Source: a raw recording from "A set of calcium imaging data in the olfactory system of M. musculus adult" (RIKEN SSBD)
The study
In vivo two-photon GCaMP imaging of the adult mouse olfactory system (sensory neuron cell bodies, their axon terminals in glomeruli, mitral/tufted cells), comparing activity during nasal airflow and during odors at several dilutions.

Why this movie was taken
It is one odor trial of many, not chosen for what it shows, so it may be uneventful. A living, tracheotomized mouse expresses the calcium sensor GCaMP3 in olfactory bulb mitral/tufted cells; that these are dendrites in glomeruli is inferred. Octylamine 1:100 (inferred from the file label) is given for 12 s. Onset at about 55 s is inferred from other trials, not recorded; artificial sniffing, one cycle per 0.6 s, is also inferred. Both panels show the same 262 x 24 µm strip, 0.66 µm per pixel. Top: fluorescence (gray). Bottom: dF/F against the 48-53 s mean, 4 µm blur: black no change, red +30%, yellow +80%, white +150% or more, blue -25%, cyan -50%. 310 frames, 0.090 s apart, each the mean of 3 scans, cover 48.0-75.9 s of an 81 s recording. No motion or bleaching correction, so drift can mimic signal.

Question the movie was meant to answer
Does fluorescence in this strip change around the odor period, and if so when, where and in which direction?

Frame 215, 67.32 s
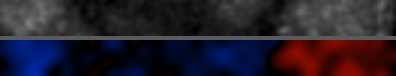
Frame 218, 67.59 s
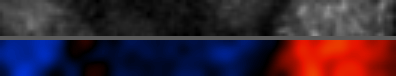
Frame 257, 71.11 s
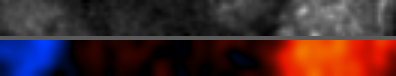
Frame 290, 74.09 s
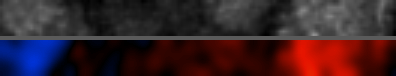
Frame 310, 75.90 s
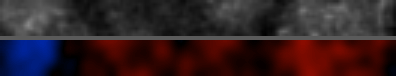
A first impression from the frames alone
One odor-excited glomerular tuft, nearly back to baseline, enters a second output phase lasting several seconds near odor end. Seen: after fading to a few percent by about 66.4 s, this tuft climbs from about 66.9 s to about +55% dF/F, keeps pulsing with the inferred sniffs, then wanes to about +13% at 75.9 s. The notes say three other octylamine trials repeat the rise within about 0.2 s. Known: cells around glomeruli can respond to odor offset. Inference: release from inhibition, recovery of desensitized axons, or a concentration-dependent block that lifts as octylamine clears. A valve-switch airflow change or a carry-over puff could look the same. The other excited tuft, about 200 µm away, goes the opposite way, so a shared optical change is unlikely.

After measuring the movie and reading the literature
One glomerulus responds twice to one odor
In one strip of a living mouse's smell centre, one cluster of output-cell branches lights up when an odor starts, fades while the odor continues, then lights up again for several seconds at about the time the odor should end, in 4 of 4 trials, while another excited cluster falls below its resting level.

What could not be tested comes first. There is no valve trace, blank trial, other duration or dilution, and no axon imaging, so a link to odor offset and every mechanism below are inference. All four trials show one field, presumably in one animal.

Seen, in 4 of 4 trials: one glomerular tuft responds twice. In the main movie the right tuft rises to about +106%, returns to baseline by 65.5-66.6 s, then climbs from 66.94 s to about +55% and wanes. The other excited tuft, on the left, falls to -14 to -20% and nearly stops pulsing. The second rise begins at 66.90-67.17 s. By threshold crossing it follows the first by 12.0-12.2 s; by breakpoint by 11.7-11.9 s, so following a 12 s exposure requires a short delay between valve opening and first signal.

Could processing have made it? Averaging three scans cannot create a seconds-long rise, and the gray panel shows it without the dF/F baseline. Amplitudes are compressed by the unsubtracted detector offset. The excerpt ends at 75.9 s, before the return to rest. Its map matches the ON map at r = 0.96-0.98 and measurable shifts are under a pixel, although full-strip registration failed in two off epochs. Pooling dendrites hides whether the same cells carry both phases.

What drives it? The tuft hardly follows the sniff before odor, yet pulses for over eight seconds afterwards, so a sniff-locked drive persists. I slightly favour residual, falling octylamine acting on a glomerulus that the higher level had adapted or over-inhibited (35%), against bulbar release or rebound (33%). The left tuft's silence counts against residual odor; the later recovery of the suppressed middle zones counts against simple field-wide release. Middle-zone modulation dips late in odor and recovers, so a modest airflow change remains possible.

Pulse timing adds a lead. In 4 of 4 trials the right tuft's pulses slip from about 0.12 to 0.30 s during odor and reach about 0.41 s by the end. Background subtraction shrinks but does not remove this, and a fixed-lag simulation does not reproduce it. The left tuft's phase moved by only about 25 degrees or less during odor. Lags just after 67 s are noisy, and two dendrite groups with fixed phases and changing weights could mimic a slip.

The nearest opened paper, PMC8474650, already reports ON plus OFF mitral/tufted glomeruli, 28 of 500, absent from sensory input. PMC13066794 finds ON and OFF sets mostly exclusive. Non-monotonic output is common (PMC11908152); adaptation delays spikes slightly (PMC4672005). The probable source was unreadable. So: a clean new case of a known kind, with an untested timing lead.

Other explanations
1. Bulbar release from inhibition or rebound, about 33%. For: middle zones fall 3-8% during odor and recover after; left tuft drops as right rises. Against: middle zones reach half-recovery at 68.1-69.8 s, after the right tuft's 67.6-67.9 s, 4 of 4; needs a sniff-locked drive that was absent before odor.
2. Peripheral: desensitized axons recovering or a transduction block lifting, about 15%. Axons not imaged; not separable.
3. Carry-over puff or valve-linked airflow change, about 12%. Against: the left tuft falls instead of rising, and the pulse lag from 70 s on is not the early one; both points weaken if the left tuft is adapted. Airflow continues, since middle zones keep pulsing, but their modulation is not constant: about 3-4% before odor, 1-2% late in odor, 1-2% at 67-70 s and 1.6-3.2% at 70-73 s. A modest airflow change is therefore not excluded.
4. Motion, focus or shared optics, under 5%. Opposite signs in two tufts, sub-pixel shifts, matching maps, four repeats.

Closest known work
Nearest: PMC8474650 (opened, passages). Two-photon M/T glomeruli; 28 of 500 measurements had both ON and OFF responses, not seen in sensory input. Same basic finding. Different: 3 s pulses, no artificial sniffing in the passages read; no pulse timing across the two phases there. Left as new: this octylamine case with 4 of 4 repeats, and the pulse-lag drift.
PMC13066794 (opened, passages): mouse M/T glomeruli, 5 s odors; ON and OFF sets nearly exclusive and anticorrelated. The left tuft fits; the right is the exception.
PMC3578271 (opened, passages): OFF responses of juxtaglomerular neurons, verified with three durations; other cells.
PMC11908152 (opened, passages): nearly half of M/T glomeruli rise then fall with concentration; no match for offset terms.
PMC4672005 (opened, passages): adaptation and dilution delay M/T spikes by medians of about 3 to 24 ms; the lag drift here is ten times larger, in calcium.
PMC8059884 (opened, passages): diverse glutamate time courses; no offset second peak in passages read.

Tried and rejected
Display scaling (gray agrees). Drift. Shared optical change (left tuft opposite). Complete loss of sniffing at offset (middle modulation persists). Scatter as sole cause of the lag drift (survives subtraction, though smaller). Trend leakage (simulation; trend alone gives 1.1% in the first window against pulses of 6-9%). A check had a coding error and was redone as a check. Order of events between tufts is not claimed: the left tuft's breakpoint in other2 (66.02 s) is unreliable and its fall in other4 reaches -10% only at 68.14 s.

